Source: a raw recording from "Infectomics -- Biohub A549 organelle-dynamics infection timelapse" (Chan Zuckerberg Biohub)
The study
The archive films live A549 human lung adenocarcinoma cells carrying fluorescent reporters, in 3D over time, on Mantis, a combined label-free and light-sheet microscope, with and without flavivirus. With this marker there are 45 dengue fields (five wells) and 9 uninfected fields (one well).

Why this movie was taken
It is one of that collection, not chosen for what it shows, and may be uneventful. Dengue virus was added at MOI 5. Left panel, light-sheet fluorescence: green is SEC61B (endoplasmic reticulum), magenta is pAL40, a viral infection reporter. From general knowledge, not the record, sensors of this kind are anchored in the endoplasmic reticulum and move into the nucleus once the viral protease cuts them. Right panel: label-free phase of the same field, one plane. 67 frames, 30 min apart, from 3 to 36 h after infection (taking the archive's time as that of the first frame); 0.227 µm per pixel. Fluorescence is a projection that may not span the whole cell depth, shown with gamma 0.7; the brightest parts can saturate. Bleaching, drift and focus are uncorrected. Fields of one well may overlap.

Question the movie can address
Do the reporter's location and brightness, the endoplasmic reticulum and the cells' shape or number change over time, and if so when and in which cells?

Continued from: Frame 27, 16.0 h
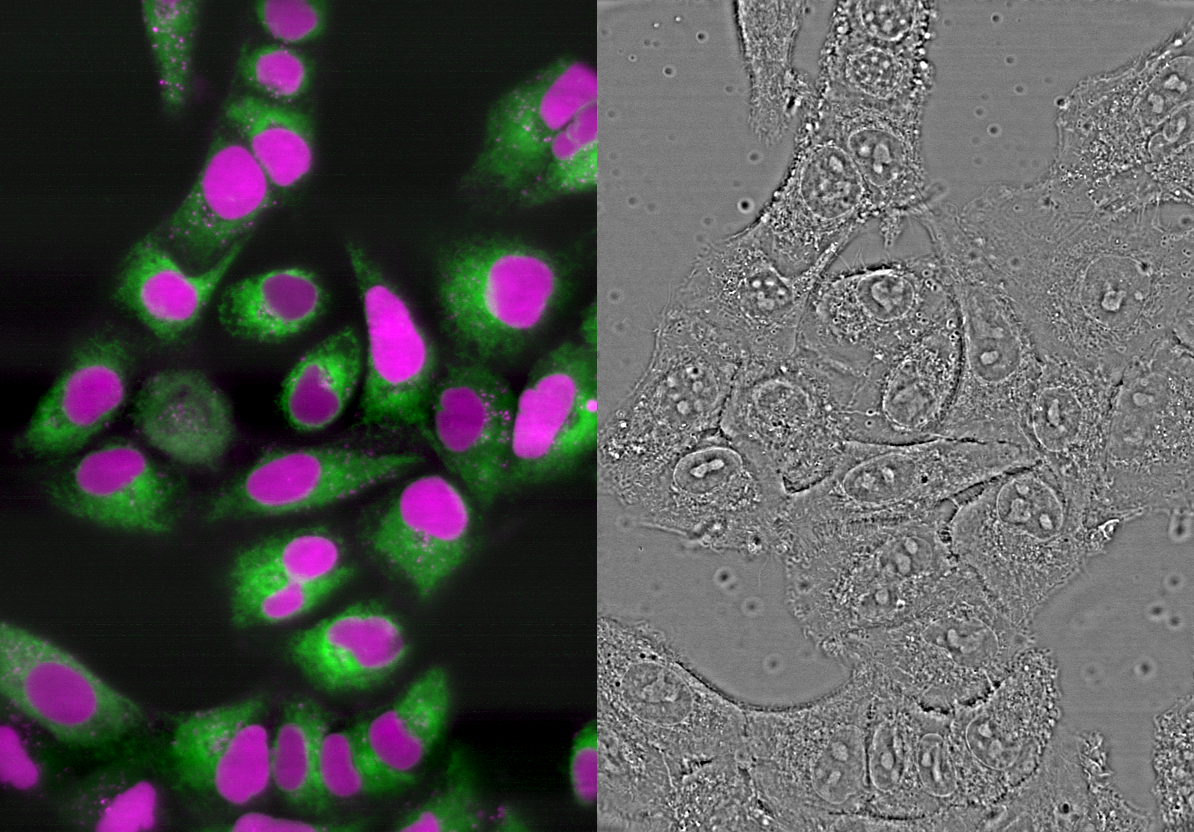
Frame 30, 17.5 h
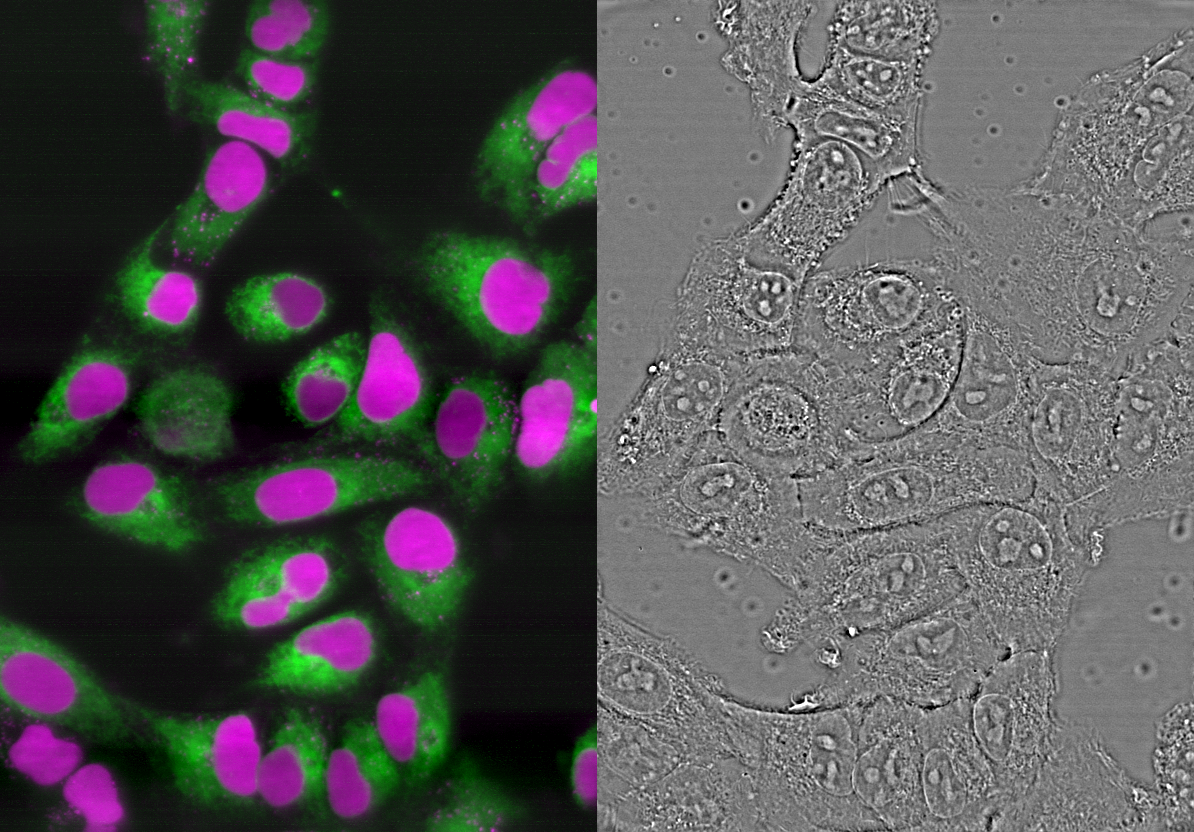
The system remains mechanically active, with no new mitotic rounding that I can see. The third cell of the upper column is being stretched sideways: the narrow cell at upper left joins its left flank by 17.5 h, while fibres fan out from its right side. Its nucleus flattens from round at 16.5 h to a transverse bar, probably because tension and crowding deform it through the cytoskeleton. The opposite happens in the tapered-nucleus cell: its trailing tail shortens and its nucleus becomes pear-shaped, supporting the earlier tension interpretation. The spindle-shaped cell also broadens again.

pAL40 still fills most nuclei, with a modest rise in the lower-left cell. The upper central daughter rises only slightly, so continuing cleavage there must be slow. In the folded-nucleus cell the cytoplasmic pAL40 falls by about a third from 16.0 h while SEC61B does not, as sensor cleavage predicts; its nucleus is still hidden from the fluorescence, so where the reporter went cannot be seen. Granules crowd over that nucleus, a rearrangement not specific to infection. In one lobed-nucleus cell, pAL40 fills the neck between the lobes, suggesting a single connected nucleus. SEC61B stays banked against one side of many nuclei.

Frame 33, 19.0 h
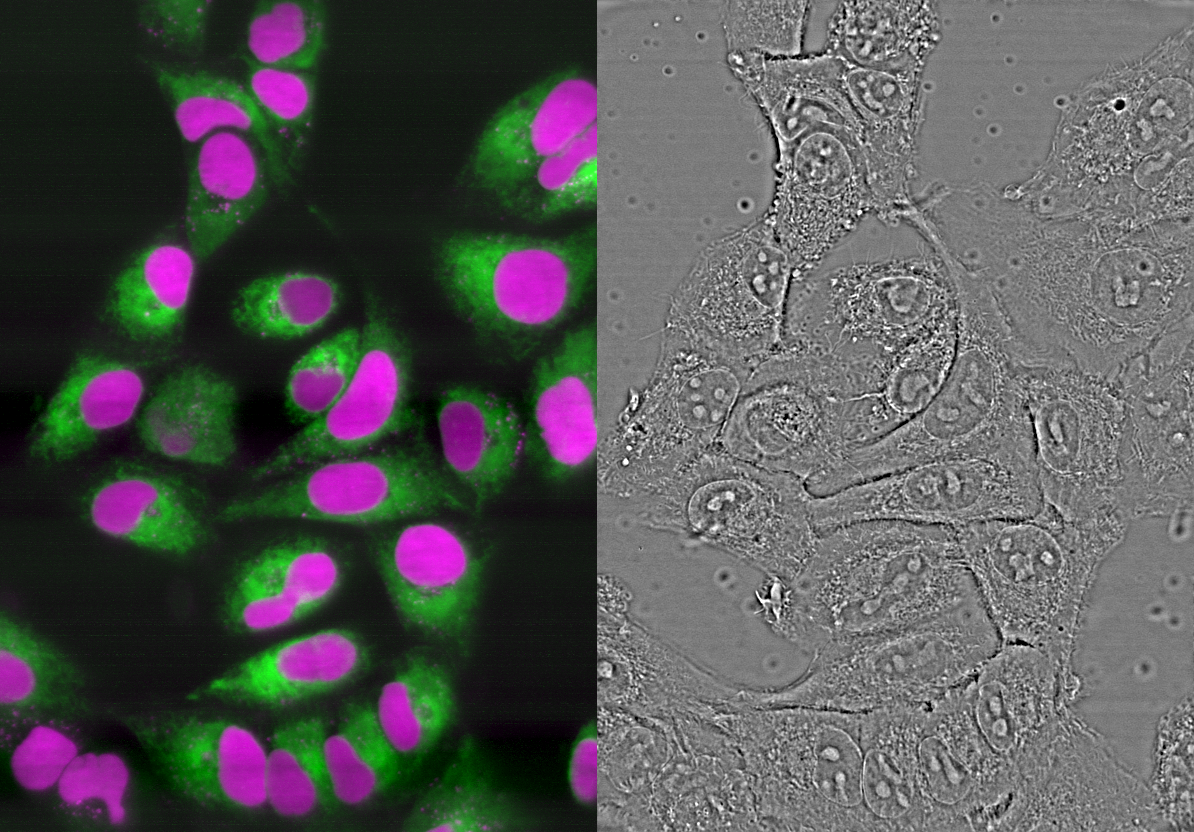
The cells spend this interval pulling on and wrapping around their neighbours, and I see no new mitotic rounding. The tapered-nucleus cell slides along the lower central daughter and sends a process beneath it. Its pear-shaped nucleus bends into a bean that follows the daughter's margin by 18.5 h, probably shaped by crowding and cytoskeletal force. The third upper-column cell shifts left, and its bar-shaped nucleus curves over the one below. Its fan of fibres collapses by 18.0 h, leaving a strand still under tension at 19.0 h. The upper-right cell extends a pointed process at 18.5 h and largely withdraws it by 19.0 h.

The folded-nucleus cell shows a small pAL40 patch at one side, clearer from 18.0 h, brighter than its fading cytoplasm. It is probably part of the nucleus returning to the imaged depth with cleaved reporter. The central daughters remain intermediate. SEC61B is now clearly reorganized: about half the measured nuclei have a flank at least twice as bright as their surroundings, against almost none in uninfected fields. In other cells, Zika and dengue gather ER into perinuclear replication compartments (PMC10754076), which would fit, though no viral protein is marked here.

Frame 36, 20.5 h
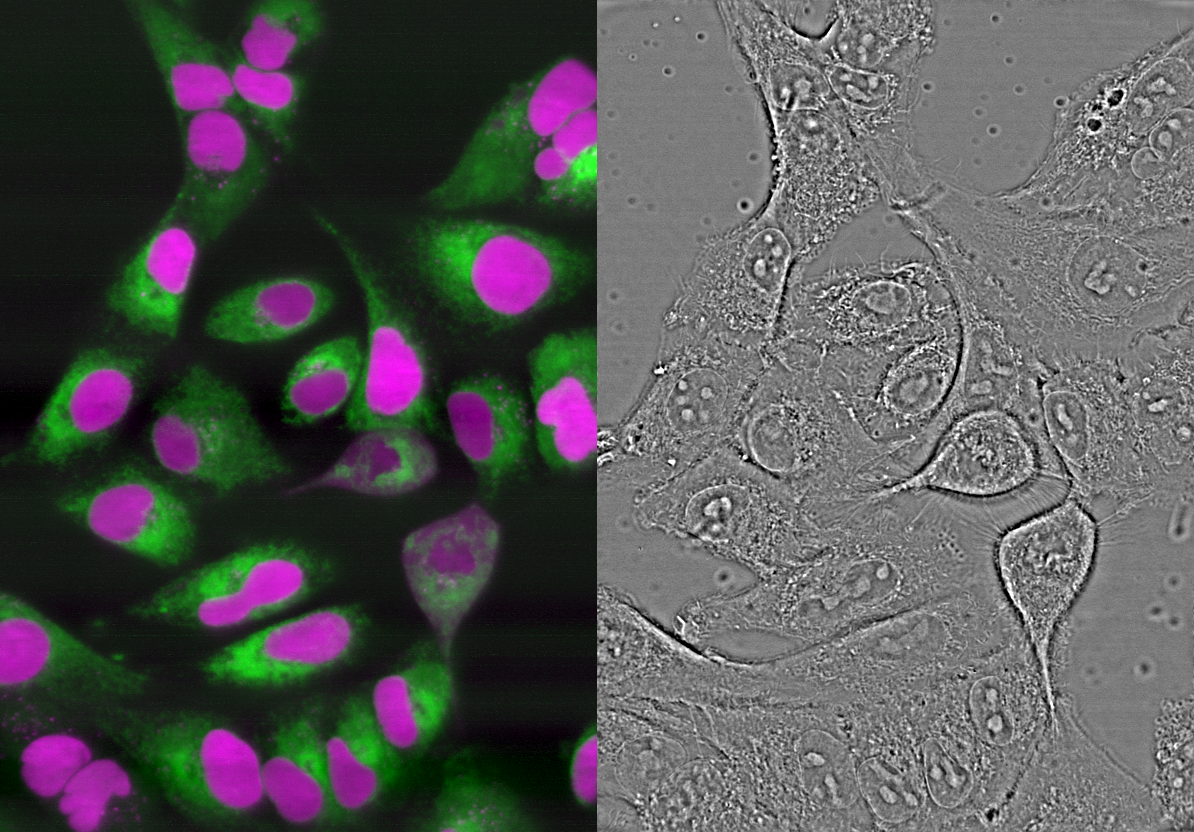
The folded-nucleus cell is now clearly among the late responders. Its small pAL40 patch becomes a compact, evenly filled nucleus by 20.0 h. Much of that sudden appearance is probably the nucleus returning to the imaged depth and unfolding, because the cytoplasmic pAL40 was already fading before the nucleus came back; it keeps falling here. That decline with a filled nucleus fits cleavage and import. Its earlier dimness therefore suggests delay rather than no infection.

The elongated cell below the tapered-nucleus cell and its lower-right neighbour enter mitosis between 20.0 and 20.5 h. Both contract onto retraction fibres and trailing tails, lose their bright nuclear pAL40 to the whole cell, and keep SEC61B out of an irregular central region, probably condensed chromosomes and spindle. Nuclear rupture in dying cells could also spill the reporter, so division remains to be confirmed.

As the elongated cell contracts, the tapered-nucleus cell withdraws its lower process and its bean-shaped nucleus straightens, consistent with released crowding. In interphase cells SEC61B stays concentrated against one side of many nuclei, unlike in uninfected fields.

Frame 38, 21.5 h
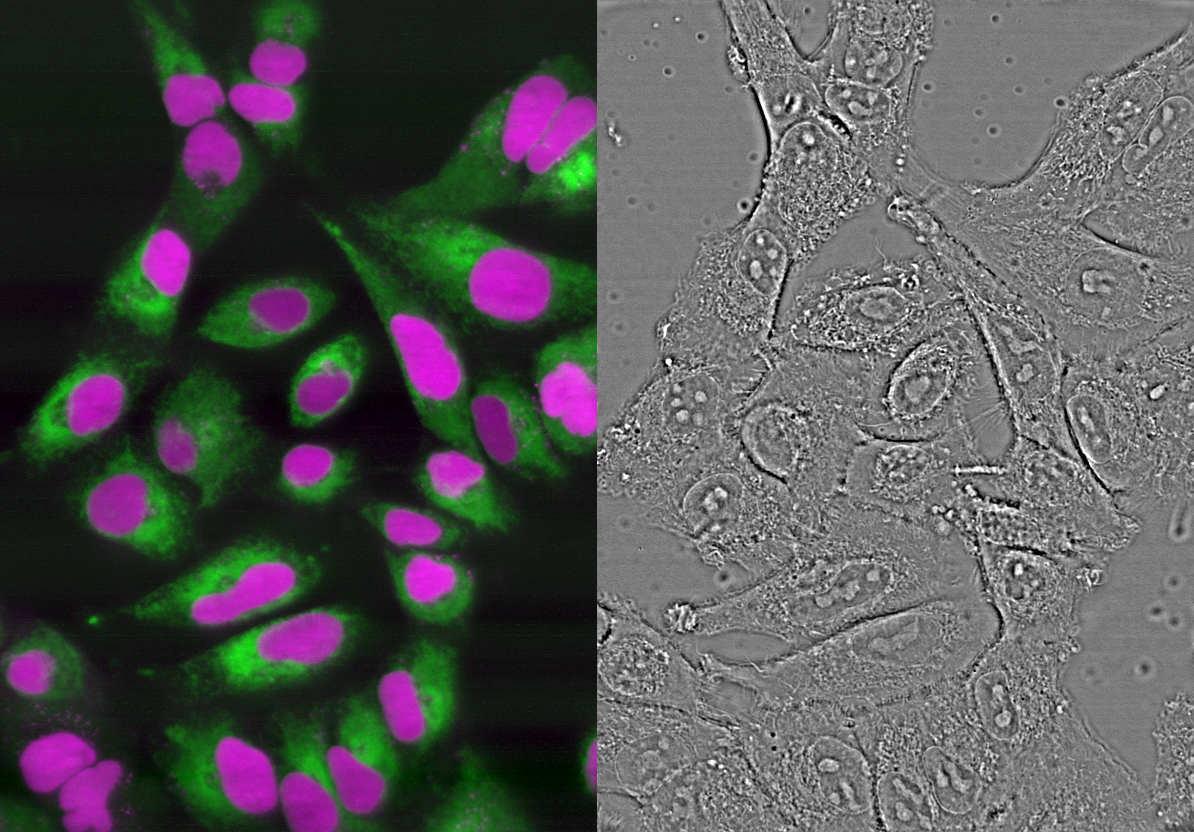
Both suspected mitoses are confirmed, which rules out the nuclear rupture I left open at 20.5 h. The elongated cell is already two daughters at 21.0 h, joined by a thin bridge with a small swelling, probably the midbody, and both nuclei have regained pAL40. Its lower-right neighbour lags: at 21.0 h it is in cytokinesis, two blebbing halves with pAL40 still diffuse, and by 21.5 h both daughters have bright nuclei and are respreading. Reporter reloading therefore follows nuclear reassembly in each cell, within about 30 min, as expected of a cleaved, soluble pool being reimported rather than cleaved afresh.

The cell at the lower-left edge also rounds at 21.0 h, disperses its pAL40, and has a compact refilled nucleus by 21.5 h; a sister probably lies out of view. Meanwhile the tapered-nucleus cell spreads downward, its nucleus elongating along its axis. The central daughters and the folded-nucleus cell gain no further nuclear pAL40. In interphase cells SEC61B remains denser on one side of many nuclei, a skew much stronger than in uninfected fields.

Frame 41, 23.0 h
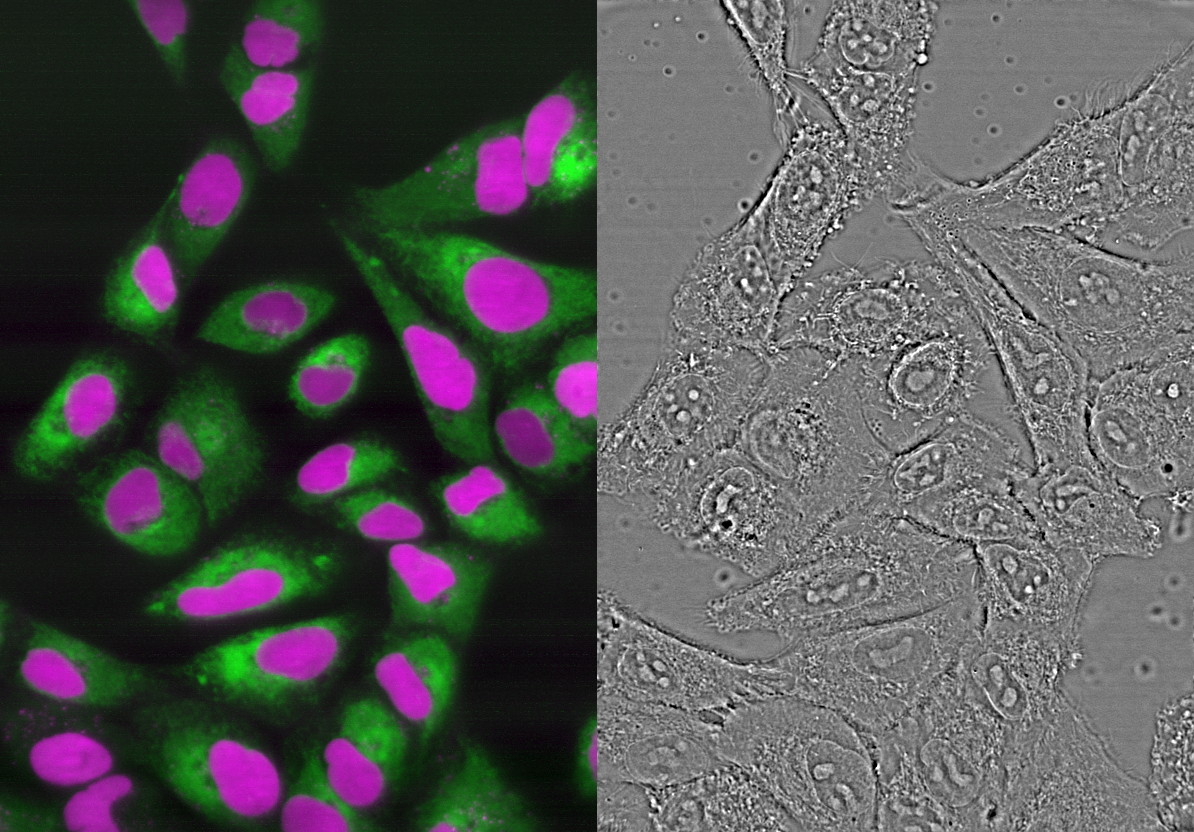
The recent daughters rebuild interphase shape and adhesions while keeping the cleaved reporter in their nuclei. All four at the lower right spread and regain visible nucleoli, with pAL40 still bright; several nuclei become indented where dense SEC61B presses against them. The lower-left-edge daughter flattens fastest, extending a broad sheet toward its neighbours by 22.5 h while its nucleus elongates.

At the top, the upper-left cell withdraws from the column between 22.0 and 22.5 h, leaving only thin strands by 23.0 h. The cell it leaves narrows along the column and its notched nucleus becomes a smooth oval, consistent with a changed balance of pulling forces.

The folded-nucleus cell, now broad and flat, gathers a compact SEC61B patch and small dark vesicles beside its nucleus from about 22.5 h. The cell just below it contracts its edge, high-contrast material collects around its nucleus from 22.0 h, and SEC61B fills a growing nuclear concavity. Because such ER masses beside nuclei recur across this field and are rare in uninfected ones, infection-related clustering is likelier than ordinary contraction, though neither cell proves it alone. I see no new mitosis, and the central daughters remain intermediate.

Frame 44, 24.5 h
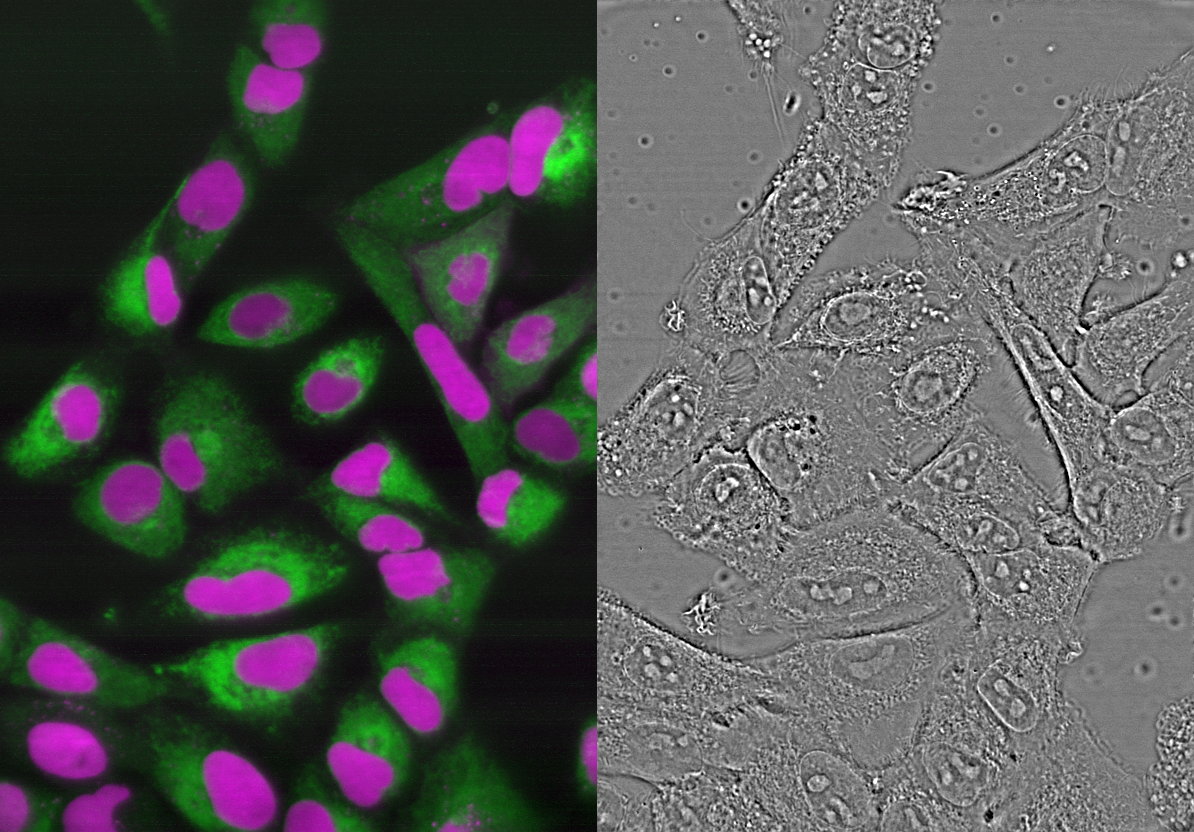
A large cell on the right divides within about an hour, adding another mitosis among cells with probable viral protease activity. Its nucleus is still large and full of pAL40 at 23.5 h; by 24.0 h the cell has pulled in its edges on retraction fibres, pAL40 has spread throughout it, and SEC61B is excluded from a central region, probably chromosomes and spindle. By 24.5 h it is two daughters with small, uneven nuclei. pAL40 is concentrating there but still hazes the cytoplasm, catching reimport before completion.

The neighbouring elongated cell broadens its upper process as space opens, while its nucleus narrows to a rod, probably under tension along the cell. The upper-left cell has almost left view, trailing retraction fibres.

Below the folded-nucleus cell, the concave nucleus becomes oval again and the surrounding granules thin out, so that deformation was reversible. In the folded-nucleus cell itself, by contrast, the compact SEC61B patch persists beside the nucleus, dark vesicles become prominent there by 24.0 h, and nuclear pAL40 rises slightly. The central daughters remain intermediate, and SEC61B stays banked against one side of many nuclei.

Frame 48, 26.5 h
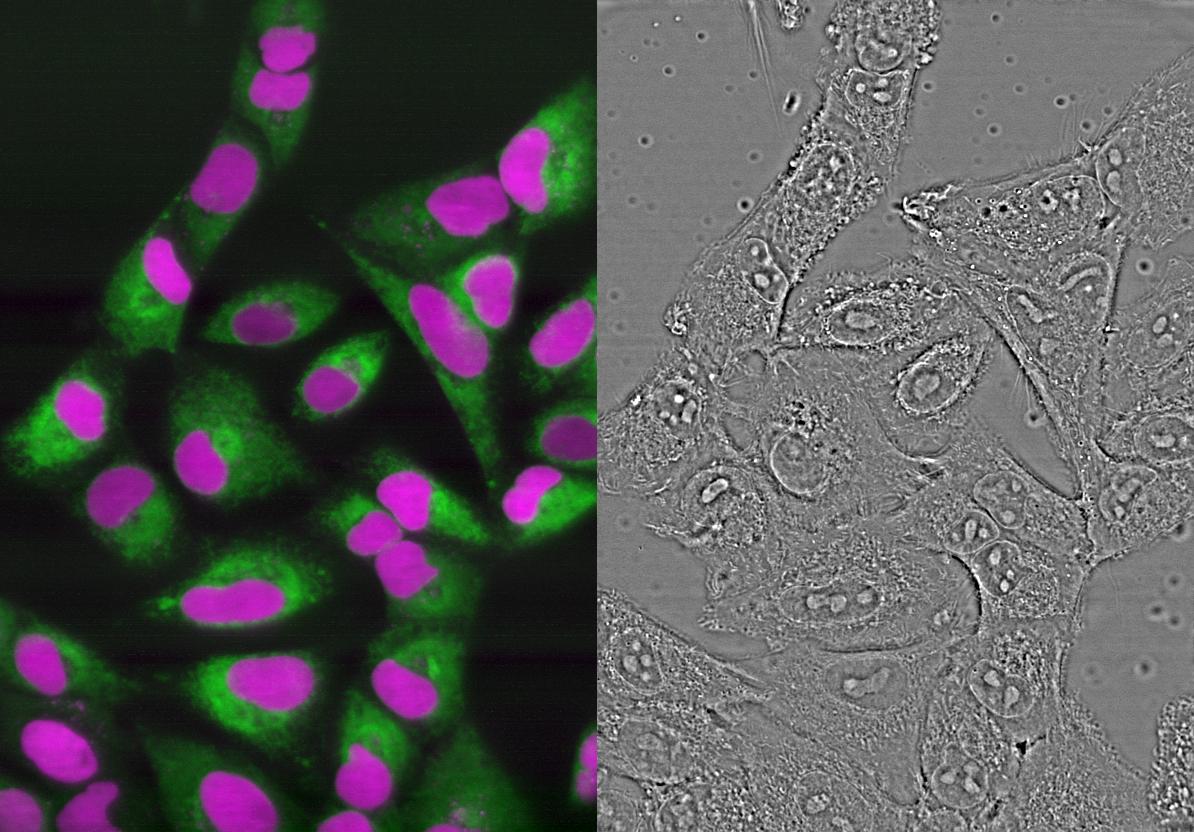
The two newest daughters on the right complete reporter reimport and rebuild their interphase ER. By 25.0 h the cytoplasmic pAL40 haze present at 24.5 h has cleared and both nuclei are bright, and SEC61B gathers beside them. The nuclei then enlarge; the one next to the elongated cell becomes notched as ER fills its concavity. Its neighbour's rod-shaped nucleus broadens to an oval by 25.5 h while the cell's ends thin, consistent with a changed balance of tension and crowding.

Vacuole-like compartments come and go in two cells. In the folded-nucleus cell, now the broad cell left of the central daughters, dark vesicles beside the nucleus peak at 25.0 h, displacing SEC61B, then shrink by 26.5 h; the upper-right cell holds one large vacuole at 25.5 h that is gone by 26.0 h. Macropinosomes or swollen endosomes would fit, and neither is specific to infection.

In this broad cell the compact SEC61B patch persists in the nuclear notch while nuclear pAL40 keeps rising, as expected of a late responder still cleaving sensor; the patch may be ER around the centrosome or viral remodelling. The central daughters remain intermediate, and I see no new mitosis.

